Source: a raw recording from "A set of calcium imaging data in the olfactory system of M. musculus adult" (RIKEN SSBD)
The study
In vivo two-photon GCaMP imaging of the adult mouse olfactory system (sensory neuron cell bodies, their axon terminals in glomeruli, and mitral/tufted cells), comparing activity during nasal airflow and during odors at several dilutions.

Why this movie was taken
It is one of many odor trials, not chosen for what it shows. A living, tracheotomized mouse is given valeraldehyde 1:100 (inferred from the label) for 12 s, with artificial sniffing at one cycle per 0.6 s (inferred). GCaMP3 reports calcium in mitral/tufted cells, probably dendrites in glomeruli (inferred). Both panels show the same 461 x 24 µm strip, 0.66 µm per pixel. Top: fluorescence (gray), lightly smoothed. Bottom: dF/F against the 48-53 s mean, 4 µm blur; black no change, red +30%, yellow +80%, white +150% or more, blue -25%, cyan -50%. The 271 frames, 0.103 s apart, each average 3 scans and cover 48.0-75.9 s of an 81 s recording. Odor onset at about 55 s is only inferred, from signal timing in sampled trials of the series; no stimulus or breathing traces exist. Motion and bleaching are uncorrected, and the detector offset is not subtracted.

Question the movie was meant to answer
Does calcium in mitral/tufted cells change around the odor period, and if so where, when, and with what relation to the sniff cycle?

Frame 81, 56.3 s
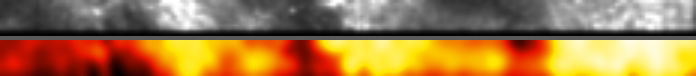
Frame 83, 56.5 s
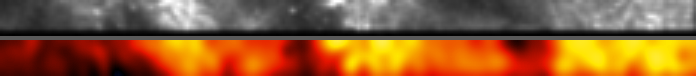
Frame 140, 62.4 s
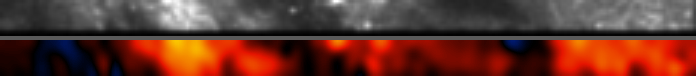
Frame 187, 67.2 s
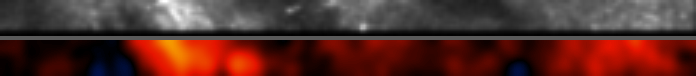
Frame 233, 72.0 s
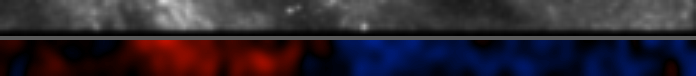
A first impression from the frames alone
The same tuft may prefer falling concentration at two time scales: late in each sniff and after the whole odor. Seen: the tuft that crests late in the cycle, drifting from about 0.2 s to nearly 0.3 s behind the leading territory, is also the one that rebounds after odor. Its late-odor crests (66.7, 67.2 s) and rebound crests (67.9, 68.5 s, later 71.6, 72.2, 72.7 s) lie roughly on one 0.6 s grid, so the rebound does not visibly reset its phase. Inference: one mechanism, such as a high-affinity input blocked or inhibited at peak concentration and released as concentration falls, could produce both the late phase and the offset response. This link is not made in the notes.

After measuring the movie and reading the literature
Odor after-response follows a different sniff beat
In all four recordings of one spot in a mouse's smell circuit, a patch lit up late in each sniff during an odor and again after the odor stopped, but the after-response came at a still later point of the sniff, so the two do not simply share one beat.

In this olfactory bulb strip one bright patch of mitral/tufted neuropil behaves unlike its neighbors: during valeraldehyde it brightens later in each sniff, and when the odor stops it brightens again while the other large territories fall to or below baseline. The first reader proposed one mechanism that prefers falling concentration, because the rebound seemed to keep the beat of the late-odor response.

What cannot be tested here comes first: there are no air-only, dilution or second-sniff-rate movies, no breathing trace, no concentration trace and no cell labels. Cause is therefore untested. The sample is four trials of one field and one odor.

The two facts hold. The late phase and the rebound occur in 4 of 4 trials. In trial 13 the lag behind the leading territory ends at 0.26 s and the rebound reaches about +74%. The drift during odor is seen in 2 of 4 trials (12, 13).

The shared beat does not hold. The leading territory's weak air rhythm has the same phase before and after odor and serves as a sniff clock. Against it the patch crests later after offset in 4 of 4 trials, abruptly (about 0.22 s) in 2 of 4 and by only 0.07-0.11 s in the others, trial 13 having the smallest step. Simulation, clipping and motion-correction checks leave this standing. The reader's stated refuting condition is met in trials 11 and 15. A second is partly met: the left territory is as late but hardly rebounds, though its signal is small.

I favor two components in one patch, at about 50%. The rebound phase is alike in all four trials (0.285-0.304 s), and a weak rhythm near that phase precedes the odor in 2 of 4. Much speaks against certainty. A difference-vector test that seemed to support the account is equally predicted by one response sliding in phase; within-trial residues are not at a fixed phase; the maps of the two responses overlap; and phase keeps creeping after offset in trial 13. A sliding response remains a serious rival, near 30%.

The display could mislead in known ways: each frame averages three scans, giving 0.1 s sampling and hiding fast timing; the uncorrected offset affects dF/F size but not phase; a 24-micrometer strip may mix structures. A linear calcium filter cannot supply a 0.22 s jump; nonlinear indicator effects were not modelled.

OFF responses to odor offset are known (PMC3578271), as are decrement-selective cells and distinct sniff phases of mitral and tufted cells. What remains new is modest: the after-response comes at a different sniff phase from the odor response of the same patch. The probable source paper could not be read.

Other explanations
1. One falling-concentration mechanism for both (the reader's idea). For: same patch; lag and rebound correlate across blocks and covary over four trials (early block lag 0.154, 0.158, 0.183, 0.183 s; rebound +37, +40, +109, +77%). Against: later sniff phase after offset in 4 of 4, abrupt in 2 of 4; a similar late rhythm in air before odor in 2 of 4; in 4 of 4 the left territory's odor-only lag (0.114-0.141 s) is at least as late as the bright patch's (0.096-0.110 s) with a block-median rebound of only -0.3 to +3.7% (0-10% by ROI fit). Left signals are small, about 5%. No concentration was measured, so a phase jump alone does not exclude it: a gradual washout could alter timing. About 12%.

2. One response whose phase slides with excitability or recent history. For: gradual drift in 12 and 13, creep after offset, and it predicts the same difference vector. Against: abrupt jumps in 11 and 15. About 30%.

3. Mitral and tufted dendrites mixed in one patch, with different sniff phases (known), or tonic rebound cut by airflow-locked inhibition. Both are forms of the two-component account; no data here choose.

4. Artefact or indicator kinetics. Against: motion, clipping and fitting checks. A first-order calcium filter can shift phase by at most a quarter cycle (0.15 s), and by 0.07 s between time constants of 0.1 and 5 s, so slow decay alone does not give 0.22 s. Nonlinear indicator effects were not modelled. About 8%.

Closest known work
Nearest: PMC3578271 (opened at passages): OFF calcium responses to odor offset in juxtaglomerular neurons. Same: calcium rise tied to odor offset. Differs: other cells, no sniff phase in the passages read. What is left as new: the rebound's sniff phase relative to the same patch's odor phase, in one field.

PMC6397952 (opened at passages): mitral/tufted cells selective for concentration increments or decrements across sniffs. Same: a falling-concentration response. Differs: spikes, awake mice, two-fold steps, total count per sniff; no link to within-sniff lag in the passages read.

PMC7378796 (opened at passages): mitral and tufted cells lock to different sniff phases (awake 95% CIs 5.19-5.58 rad for tufted, 0.42-2.07 rad for mitral). Differs: no odor-offset component in the passages read.

PMC3432043 (opened at passages): one mitral/tufted cell can show different respiratory membrane oscillations according to excitability. Differs: intracellular, rat, no rebound phase in the passages read. It favors the sliding-phase rival as much as mine.

PMC6597857 (opened at passages): diverse inhalation-linked latencies under artificial inhalation, even among sister tufted cells, and suppression by clean air. Differs: no offset rebound in the passages read.

PMC3610170 (opened at passages): M/T glomerular imaging; odor offset can give apparent responses when sniff bursts occur. Here the sniff clock does not change.

PMC12236928 and PMC4672005 (opened at passages): timing with concentration and adaptation; no matching offset phase result seen.

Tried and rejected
- Difference vectors between trials as proof of two components: withdrawn. A single response rotating from 0.071 to 0.182 s predicts 0.283-0.310 s, the same as observed.
- Within-trial residues: not a fixed phase (0.19-0.32 s in trial 12, 0.32-0.38 s in 13), and 2-4% residues also appear in the steady trials.
- Separating components by pixel inside the patch: maps overlap, r 0.65-0.94.
- Predicting rebound from lag within the patch: rho -0.09 to 0.42.
- Raw crest picking: sampling too coarse.
- Fitted period as evidence of drift (0.617 s after odor in trial 13): inconsistent across trials.
- Control territory: difference vectors in the leading territory are at most 3.2%. Its pre-odor ones (1.4-1.8% at 0.30 s) are only a weaker in-phase rhythm, showing that an antiphase difference can mean loss of signal. In the bright patch the pre-odor rhythm itself lies at 0.31-0.37 s.
- Motion, clipping, fit bias and linear indicator filtering as causes: checks.

